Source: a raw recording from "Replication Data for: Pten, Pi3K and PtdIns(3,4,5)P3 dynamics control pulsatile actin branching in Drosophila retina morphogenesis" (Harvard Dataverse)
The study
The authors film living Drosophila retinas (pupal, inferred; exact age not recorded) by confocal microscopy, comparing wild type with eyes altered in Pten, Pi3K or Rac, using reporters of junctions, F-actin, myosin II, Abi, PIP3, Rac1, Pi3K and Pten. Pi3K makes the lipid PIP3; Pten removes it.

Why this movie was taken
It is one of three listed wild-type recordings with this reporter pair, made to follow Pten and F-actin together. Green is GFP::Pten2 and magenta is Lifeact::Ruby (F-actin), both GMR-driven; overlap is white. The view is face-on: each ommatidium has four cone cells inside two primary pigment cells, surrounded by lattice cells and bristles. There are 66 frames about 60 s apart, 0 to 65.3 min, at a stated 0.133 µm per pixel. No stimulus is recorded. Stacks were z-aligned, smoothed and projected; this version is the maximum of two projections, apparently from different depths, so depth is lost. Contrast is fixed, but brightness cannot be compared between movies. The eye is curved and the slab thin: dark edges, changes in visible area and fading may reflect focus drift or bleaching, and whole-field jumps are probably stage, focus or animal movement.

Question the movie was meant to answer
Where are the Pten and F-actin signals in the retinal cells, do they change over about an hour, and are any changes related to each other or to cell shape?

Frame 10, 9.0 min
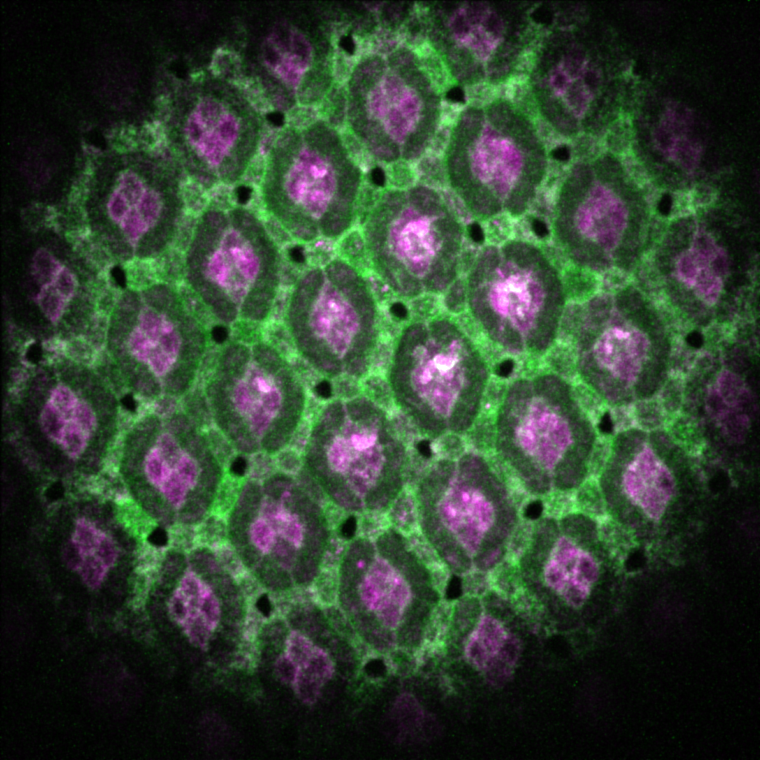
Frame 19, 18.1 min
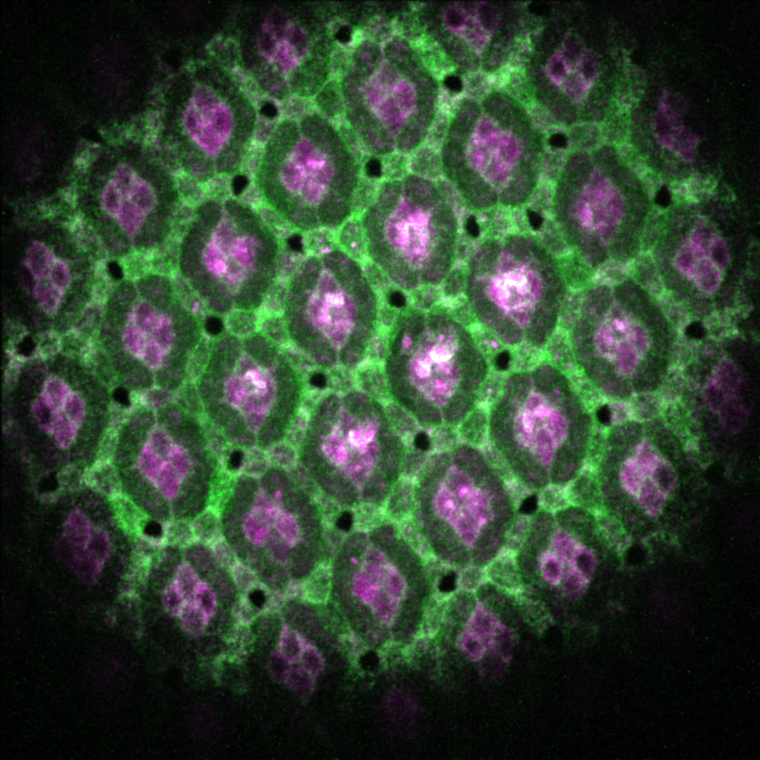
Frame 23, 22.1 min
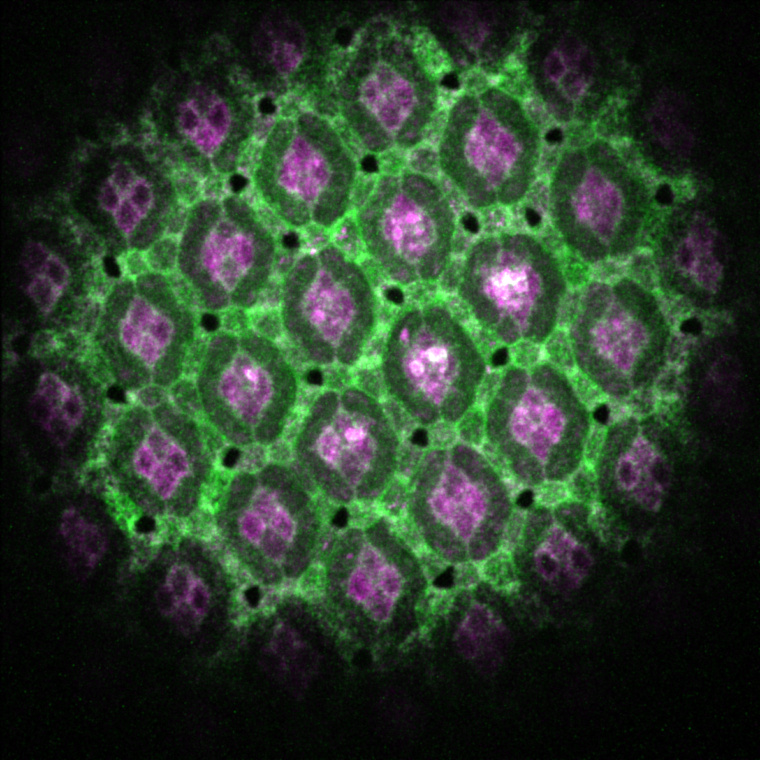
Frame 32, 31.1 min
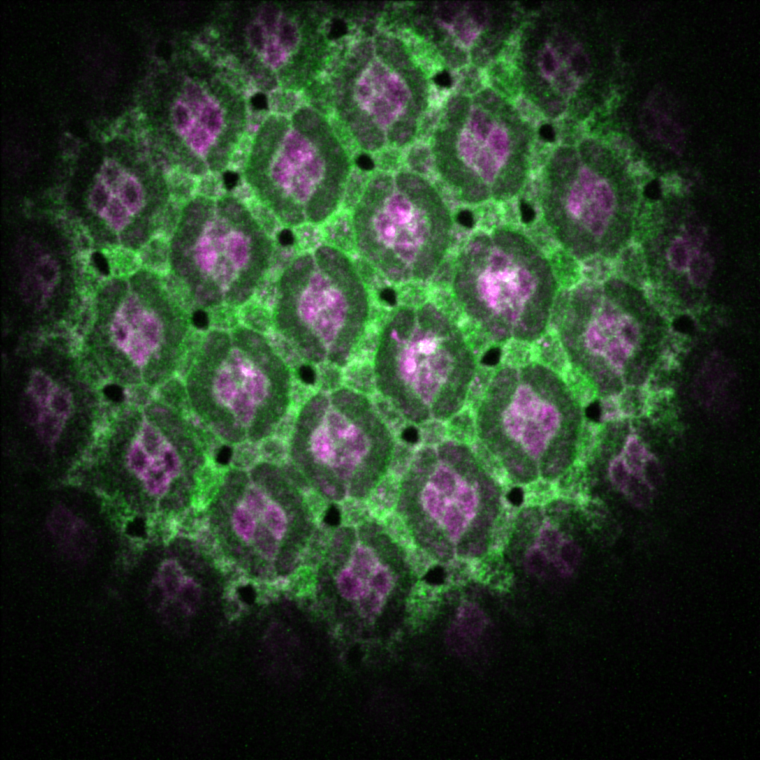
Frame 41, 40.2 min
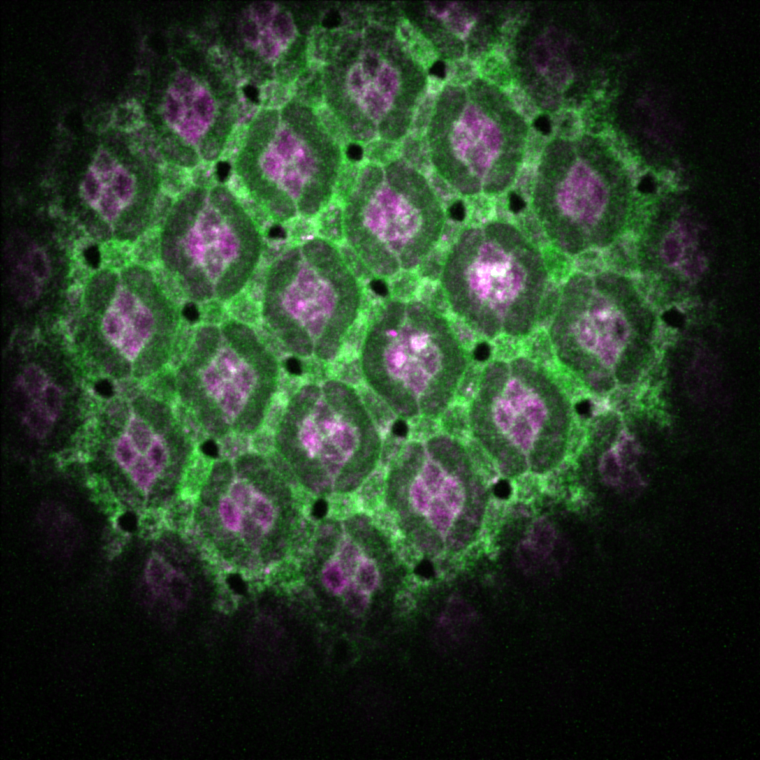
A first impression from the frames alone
The edge body appears after cone flaps extend, shifts from mixed label to Lifeact alone, then moves out and back for about 50 min. Seen: a pale body with some Pten appears at about 9 to 11 min, while actin-rich flaps reach over the primary cell. It is Lifeact-dominant by 13 to 15 min, becomes a streak with a tail at 28 to 31, sits clear of the border at 44 to 49 and lies beside it again later. Established: GFP loses fluorescence in acidic compartments more readily than many red proteins. Inference: either a tethered actin process, or a cone-membrane fragment taken up by the primary cell and acidified. The tail favours a process; the loss of Pten label favours a maturing compartment. Continuity across dim frames is assumed.

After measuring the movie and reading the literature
One cone-edge body loses Pten, keeps Lifeact
In 1 of 3 detached bodies seen at the edge of the lens-forming cone cells in one fly-eye movie, the Pten signal faded while the actin marker stayed, and when the body was stretched it usually pointed back to the cone cells, so it is more likely a thin actin-rich process than a swallowed fragment.

The tests needed to call this uptake (a pH or lysosome marker, separate cone and primary membrane labels, full depth) cannot be run on this movie. Two tests that could be run went against uptake: the ring at birth is not unusual, and the stretched body points to the cone cells.

Each ommatidium has four cone cells collared by two primary pigment cells. In the most active unit a small body lies over one primary cell from about frame 10 to frame 66. Its Pten-to-Lifeact ratio falls from 0.48 at frame 11 to about 0.2 by frame 14, rebounds to 0.23-0.35 at frames 21-27, then settles near 0.1, while the neighbouring cone interior stays at 0.4-0.65. The trend survives permutation of five-frame blocks (r=-0.80, p=0.0004). Of cone pixels equally bright in red, 56% were poorer in Pten than the body at frames 11-13, and none at frames 45-57. The body's area shrinks two- to threefold and its total red about halves. It moves from 3.1 to about 5 um from the unit's centre and back to 3.3-3.9 um.

This happened in 1 of 3 detached bodies. The other two, and a flap base in the same unit, were Pten-poor from the first reliable measurement. Being Pten-poor is therefore an ordinary state for Lifeact-rich bodies here and does not by itself show acidification.

The body pointed at the cone cells in 17 of 20 elongated frames, flickered, and returned to the border. A tethered actin-rich process therefore fits best, at about 48%. A maturing compartment, about 28%, explains the lasting loss of green and the clear gap at frames 45-54. No continuous tether was seen throughout, so neither is shown.

A hollow ring is visible at frames 8 and 10, but 10-19% of cone-edge positions look as ring-like by the same score, and frame 9 does not, so I drop it as evidence.

The images are a maximum of two projections, which hides weak green in the body under the primary cell's green and lets depth changes alter shape and label. The steady cone ratio and gradual change argue against this as the whole cause, but I leave it about 12%. The body nearly vanishes at frame 39; small jumps (0.38-0.55 um) and no close neighbour make one object likely, not certain.

No second case was found in two sister movies, though that search was weak. The paper could not be found; the record is silent. The closest case opened is border cells nibbling nurse cells. What remains new is one described event, not a mechanism.

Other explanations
1. Compartment: a cone-edge fragment or closed cup taken into the primary cell and acidified, about 28% (lowered). For: fading of green with persistent red, shrinkage, separation at f45-54; green proteins can be quenched in lysosomes while mRuby persists. Against: consistent pointing to the cone cells, return to the border, integrated red halves, ratio rebounds at f21-27, the birth ring is not special, and bodies B and C are Pten-poor when first measurable. No pH, lysosome or membrane test is possible here.
2. More than one object linked across f39, f40, f58, about 12%. Against: small jumps, no neighbour. For: one-minute frames and near-total loss at f39.
3. Depth/projection effect: maximum of two projections plus focus drift brings a Pten-poor part into view and hides its green under the primary cell's green, about 12%. For: primary-cell green of 75-100 masks weak body green; flicker. Against: cone ratio steady and change progressive.
Bleaching, saturation or display scaling: below 2%.

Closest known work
PMC13079925 (opened) is nearest for uptake: wild-type fly border cells nibble living nurse cells. Same: fly somatic cells taking neighbour fragments, red fragments inside. Different: ovary, donor-specific labels, Lysotracker; no Pten and no eye.
PMC12848579 (opened at passages) is nearest for tissue: GMR-Lifeact in pupal pigment cells, primary cells as a collar and awning around cone cells; cone cells excluded. The passages found do not describe these bodies.
PMC7616836 (opened): macropinocytic cups, actin ringing PIP3, PTEN excluded.
PMC10085801 (opened): GFP quenching against stable red proteins in worm lysosomes; a marker property only.
PMC8590015, PMC4922577, PMC6304743: search hits only.
Left as new: one record of a cone-edge body in the living fly eye whose Pten-to-Lifeact ratio falls over tens of minutes; the mechanism is not new or shown.

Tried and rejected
Hollow ring as a distinctive birth event: rejected by its own null. Bleaching or gain: rejected, cone ratio flat. Naive Spearman p: replaced by block permutation. Bridge/gap measure mostly measured its own thresholds; cone-mask distance merged with the body; neither is used. Annulus census was dominated by border bumps and noise at low thresholds, though it recovered this body at f55-66; sister-movie counts are not interpreted. Candidate at (537,398), f16-35, was not a discrete body. Lattice puncta counts were not checked by eye and are not used.

